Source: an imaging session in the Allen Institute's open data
# A visual cortex that registers what the mouse does not report

On its first day with eight new photographs, this mouse did badly. It had been trained to lick for water whenever one picture gave way to another. It reported 36 of 318 changes, and gave up after 35 minutes. Its visual cortex kept following the pictures. On 87% of the missed changes, the activity of just 232 neurons was enough to name the new picture.

The neurons described the pictures best during running, yet the mouse reported mostly when it paused. The one picture it never licked for drove them at least as hard as the average picture. In this session, a stronger signal in these cells did not make a report more likely.

## The circuit and the experiment

The cells are excitatory neurons: 144 in the primary visual cortex (V1) and 88 in the neighbouring lateromedial area (LM), one of V1's main targets. They lay 270 and 275 micrometres deep, roughly the bottom of layer 2/3, where many neurons send output to other cortical areas. Both groups were imaged together, about 11 times a second, in one adult male mouse. The cells made the calcium sensor GCaMP6f. An "event" below is a detected calcium transient, probably a short burst of spikes, and "activity" is the summed size of events. Weaker firing goes largely uncounted.

The mouse stood head-fixed on a wheel. For an hour, a picture flashed for a quarter of a second every three quarters of a second, repeating until another replaced it. A lick counted as a report if it came before the next flash. About one flash in twenty-five was omitted. A grey screen came before and after the task, and a short film ended the session.

The mouse's reports were rare and slow, with a median delay of 0.62 seconds, and 13 other changes drew a lick just too late. But the reports were not random. In the first 35 minutes it licked to 21% of changes and to about 3% of repeated flashes. Then it stopped working and let the last 143 changes pass.

A little screen light leaked into the microscope, shifting a typical cell's signal by up to 5%. The leak confirmed the picture timing to within about 30 milliseconds. It did not create the picture code: events in the first 75 milliseconds after a change, when there was leak but no neural response yet, identified pictures only at chance.

## 1. Even slight movement turns the cortex up

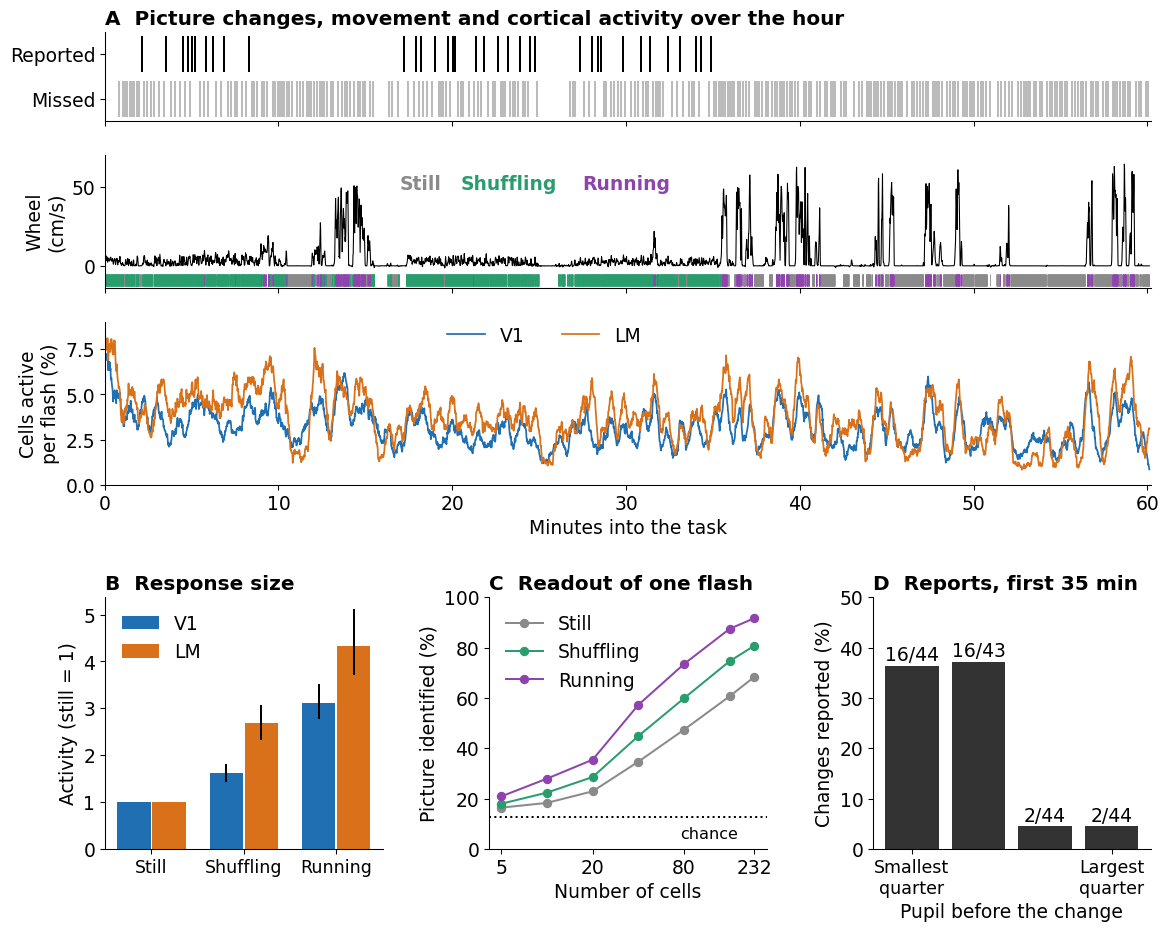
The mouse had three ways of spending its time (panel A). It stood still, it ran in bursts averaging 32 cm/s, or it shuffled at an average of under 3 cm/s. Shuffling was its working posture and largely ended when it gave up the task. The steps kept time with the screen, quickening after each flash and slowing when one was omitted.

Shuffling raised activity to 1.6 times the still level in V1 and 2.7 times in LM. Running raised it to 3.1 and 4.3 times (panel B). The increase came mostly from more cells answering each flash. From stillness to running, the active share rose from 2.1% to 5.9%, while the response of an active cell grew by only a quarter. Running reliably boosted 134 cells and suppressed six. It also raised activity on the grey screen, about twofold in V1 and fourfold in LM, so the effect is not purely visual.

The extra activity carried information, which makes brain motion an unlikely cause. A linear readout, tested on flashes it had not been trained on, named the picture from a single flash 68% of the time during stillness, 81% during shuffling and 92% during running. Chance is 12.5%. Eighty cells in the running mouse did about as well as all 232 in the still one (panel C).

Arousal, as measured by the pupil, does not explain it all. At equal pupil size, shuffling still raised activity 1.5-fold in V1 and 2.4-fold in LM. Nor was working enough: when the working mouse briefly stopped, activity fell to the still level or below. Two cautions apply. Event counting magnifies the effect, and plain fluorescence responses rose about 2.3-fold with running in both areas. Also, the typical V1 cell gained about as much from running as the typical LM cell. V1's average was held down partly by five cells that preferred stillness and supplied 27% of its activity at rest.

Locomotion is known to strengthen visual responses, and it also recruits several classes of inhibitory neuron (Pakan and colleagues, eLife, 2016). The likely mechanism here is a modulatory input that brings many nearly silent cells closer to firing. What stands out is how little movement was needed.

## 2. The mouse reports when it has paused and its pupil is small

While the mouse was still working, it reported 29 of 79 changes that arrived during a pause, with the wheel below 1 cm/s, and 7 of 96 that arrived while it moved. Pupil size, which rose and fell with movement, told the same story. The mouse reported 32 of 87 changes when its pupil was smaller than the median and 4 of 88 when it was larger (panel D above). Yet the cells named the new picture at least as well with the large pupil, about 90% of the time.

Both effects held after allowing for which pictures were shown and for the time since the last change or reward. Part of each came from one eight-minute lapse that included hard running. Outside that lapse, pausing still predicted reports, 50% against 10%, but the pupil added little once movement and pictures were allowed for. Neither was enough by itself, since 100 changes found the mouse stationary after it had quit.

Reported changes did not evoke detectably larger responses than missed ones. Before the lick, the fluorescence rise on reported changes was 93% of that on misses. Event activity was only 63%, but mostly because reports came during pauses and favoured certain pictures. For the same picture, movement and pupil size it was 93%, give or take 27 points. The pattern across cells said little about the choice beyond those factors.

Mice are known to perform best at intermediate levels of pupil size and movement (Hulsey and colleagues, Cell Reports, 2024), and this animal may show the over-aroused side of that curve. With a large pupil, responses to repeats grew proportionally more than responses to changes, so a change evoked 1.7 times the preceding activity instead of 2.3 times. But pausing left that ratio unchanged, and false licks to repeats were also more common after a pause. A pause may simply mark a mouse that is ready to lick, a state probably set by circuits that decide whether to act.

## 3. Some changes are reported in only one direction

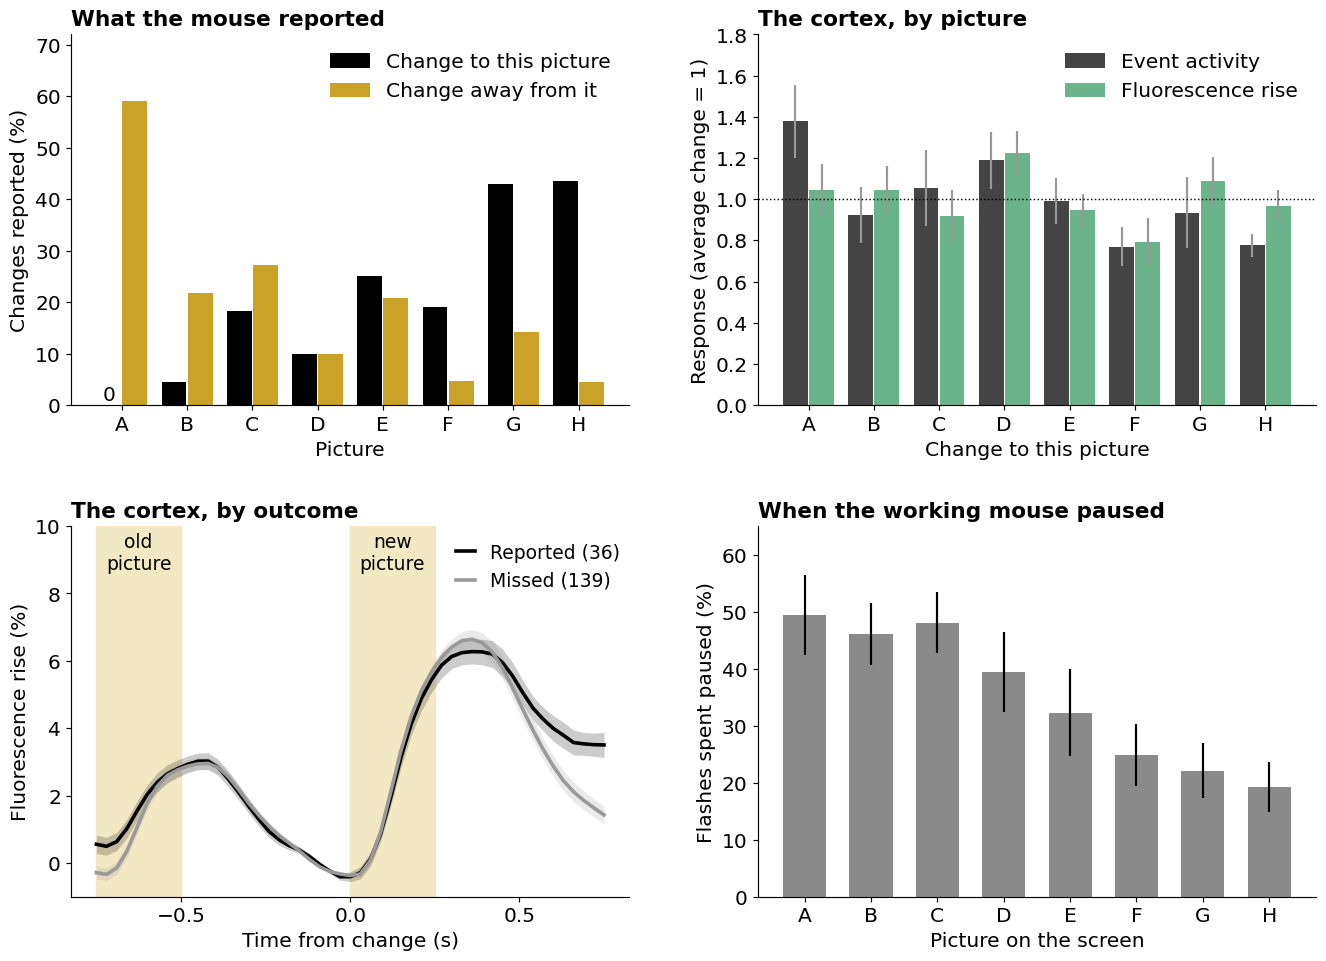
The pictures are lettered here by how the mouse treated them. In the first 35 minutes, it reported 13 of 22 changes away from picture A and none of 22 changes to it. Picture H worked the other way round, with 10 of 23 arrivals reported and 1 of 22 departures (top left). An imbalance as large as A's never appeared in 20,000 shuffles of the outcomes.

The mouse behaved as though the pictures lay on a ladder and it licked for steps up. Such a ladder ranked a reported change above a missed one in 78% of held-out comparisons. A rule that ignored the direction of the change managed 58%.

The neurons did not share this blind spot. The arrival of A evoked 1.4 times the event activity of the average change and an ordinary rise in fluorescence (top right). The cells identified A on 80% of its arrivals. Across all pictures, fluorescence on reported and missed changes parted only after half a second, as licking began (bottom left).

Lopsided detection is known in this task, and a model built on depressing synapses reproduces part of it (Hu and colleagues, PLoS Computational Biology, 2021). In the simplest version of that idea, the picture that evokes the biggest fresh response should be the easiest to detect. Summed activity in these two patches of cortex does not follow that rule.

The same ladder showed in the mouse's feet. While working, it paused on 49% of flashes of A and only 19% of flashes of H (bottom right), so a change away from A more often found it ready. That is only part of the answer, because the ladder held at equal movement and pupil size. Brightness is an unlikely cue: flashes of A and H, at opposite ends of the ladder, constricted the pupil most, both by about 2%. The cue remains unknown, and it may have lain in a part of the visual field that these cells do not cover.

## 4. Most cells are selective, and almost none is dependable

Activity depended reliably on the picture in 79% of V1 cells and 70% of LM cells. About half of those cells exceeded half their maximum response for one picture only. But the median selective cell produced an event on just 9% of flashes of its best picture in V1, and 11% in LM. Only five cells answered their best picture more than half the time. An average flash activated about eight of the 232.

The median cell had 2.2 events a minute in V1 and 2.9 in LM, compared with 0.9 on the grey screen. A typical event raised fluorescence by about 55%, and the largest tenth of a cell's events carried roughly a quarter of its activity. Activity was more unequal between cells: 18 cells supplied half of V1's total and 11 supplied half of LM's.

A reader of this code therefore needs many neurons. Twenty random cells identified the picture on 27% of flashes, 80 cells on 56%, and all 232 on 77%, with no sign of a ceiling. Twenty well-chosen cells reached 59%. Cell for cell, V1 and LM did about equally well.

Many quiet cells may simply have lacked the right stimulus. Of the 56 cells with no picture preference, 31 responded reliably to the film, though the mouse also ran more then. The cells that had supplied half of each area's task activity supplied only 31% in V1 and 26% in LM during the film. The probable mechanism is selective input that usually stays below the threshold for a burst. That would also explain why a general push from movement recruits so many more cells.

## 5. LM's busiest cell signals that the picture has gone

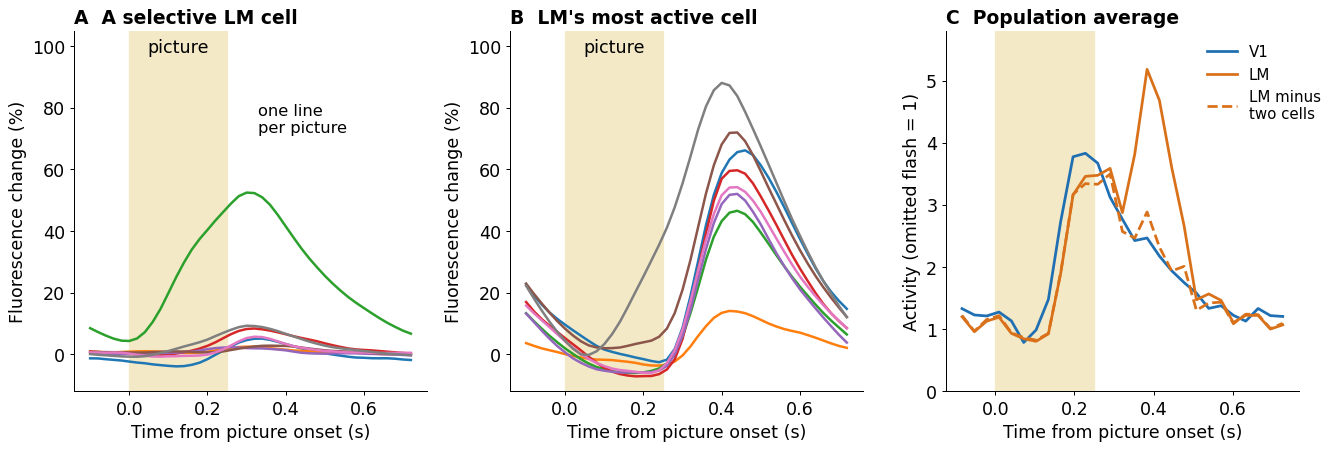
Most selective cells began responding while their preferred picture was on the screen (panel A). LM's most active cell did something else. It stayed nearly quiet during seven of the eight pictures, and rose within about a tenth of a second of the disappearance of all eight (panel B). It produced an event on 29% of all flashes. Five LM cells and one V1 cell had such offset responses to at least five pictures.

The two strongest supplied 21% of LM's flash-related activity. They gave the LM average a second peak, about 0.39 seconds after picture onset, that was taller than the first. This could easily be mistaken for a late wave of feedback across the whole area. Without those two cells it nearly vanished, and LM's time course resembled V1's (panel C).

The offset responses were visual, though strongly boosted by movement. They persisted in the still mouse at about a tenth of their running size, disappeared when a flash was omitted, and were far larger than the signal in the surrounding tissue. They also followed pictures that leaked more light than the grey screen and pictures that leaked less. The two leading cells lay more than a third of the imaged field apart, yet their flash-to-flash fluctuations were correlated at 0.46. One is small enough to be a dendrite, but they fired independently during the film, so they are probably separate neurons that share an input.

A plausible mechanism is rebound from inhibition that almost any picture recruits. Such cells could mark when a stimulus ends while their neighbours say what it was. With one patch of each area, it is not possible to say that LM generally has more of them.

## 6. Repetition leaves a memory that outlasts a missing flash

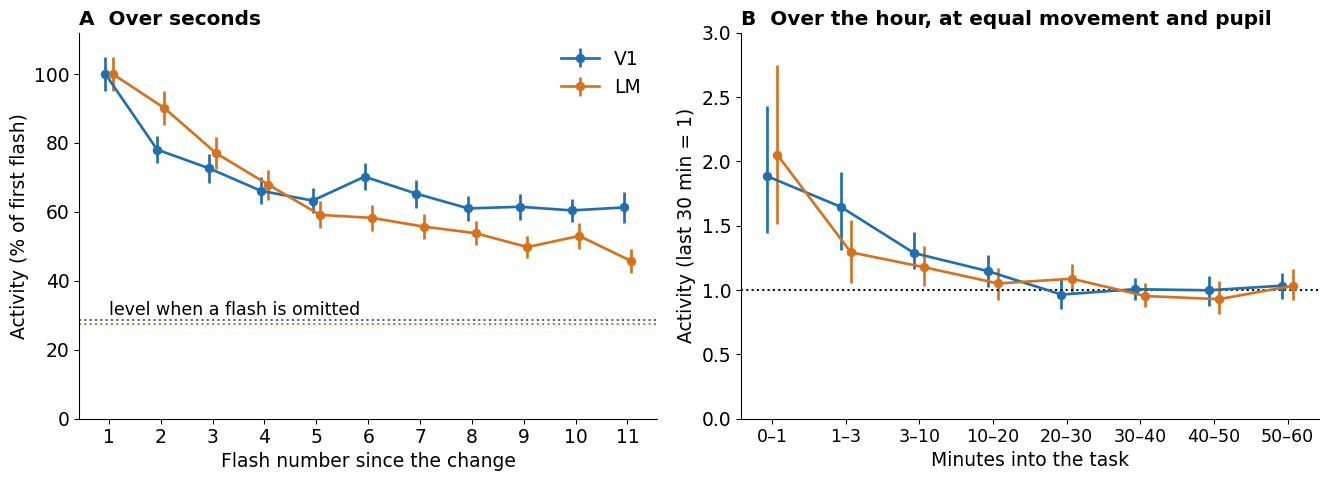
Activity was greatest on the first flash of a new picture. By flashes six to eleven it had fallen to 64% of that level in V1 and 54% in LM (panel A). V1 took its biggest step at once, dropping to 78% on the second flash. LM was still at 90% then, but sank further. The decline was the same or slightly greater when the mouse did not lick, and it occurred in all three movement states.

In V1, repetition spared the strongest responses. Cells kept 76% of their response to their best picture and 57% of their response to the others, so their tuning narrowed. In LM the gap was smaller, 58% against 50%.

An omitted flash lengthened the grey pause from 0.5 to 1.25 seconds and brought only partial recovery. The next response was 100% of the one before the gap in V1 and 91% in LM, but responses would normally have kept falling. Compared with an equally late repeat at equal movement, about a quarter more cells answered, and activity was roughly a tenth higher. It still reached only three quarters of the response to a change. During the gap, activity fell to half that on a repeat. Only three cells were reliably more active then than during a flash, and they answered just 9–14% of omissions.

The circuit thus keeps a trace of the recent picture with little sign of sustained firing. Synapses that weaken with use and recover over seconds would do this, as Hu and colleagues proposed. The trace was usable: a readout ranked a change flash above the repeat before it in 79% of comparisons. But held to the mouse's 3% rate of false licks, it caught only 29% of changes, little more than the working mouse did. A readout given its own memory, comparing the picture the cells named with the previous three flashes, caught 86%.

## 7. The opening surge is over in minutes

At equal movement and pupil size, both areas were about twice as active in the first minute as in the last half hour (panel B above). Three cells in each area supplied much of the excess, about 40% in V1 and 65% in LM. Over the next two minutes, LM fell to 1.3 times its final level and V1 to 1.6. From 20 minutes on, both were flat. Resting fluorescence changed by less than 1% over the hour, so fading of the sensor is not the cause. Picture preferences largely persisted, with a median correlation of 0.76 between the first and last 20 minutes.

New pictures are known to drive these neurons more than familiar ones, possibly through interneurons that release them from inhibition (Garrett and colleagues, eLife, 2020). But the surge here did not clearly belong to the first sight of each picture. At equal movement and pupil size, the five pictures introduced in the first minute evoked 1.4 to 2.4 times their later response. The three introduced afterwards evoked 1.1 to 2.2 times, on average about the same as pictures that were returning in those minutes.

The first minute also held the end of a long grey screen and five free drops of water. The surge may therefore reflect a new situation as much as new pictures. No familiar pictures were shown that day to settle the matter.

After the surge, the cortex did not tire. Late in the hour, long after the mouse had quit, running brought responses at least as large as those during early running. In this one animal, the state of the body moved these neurons more than an hour of experience did.

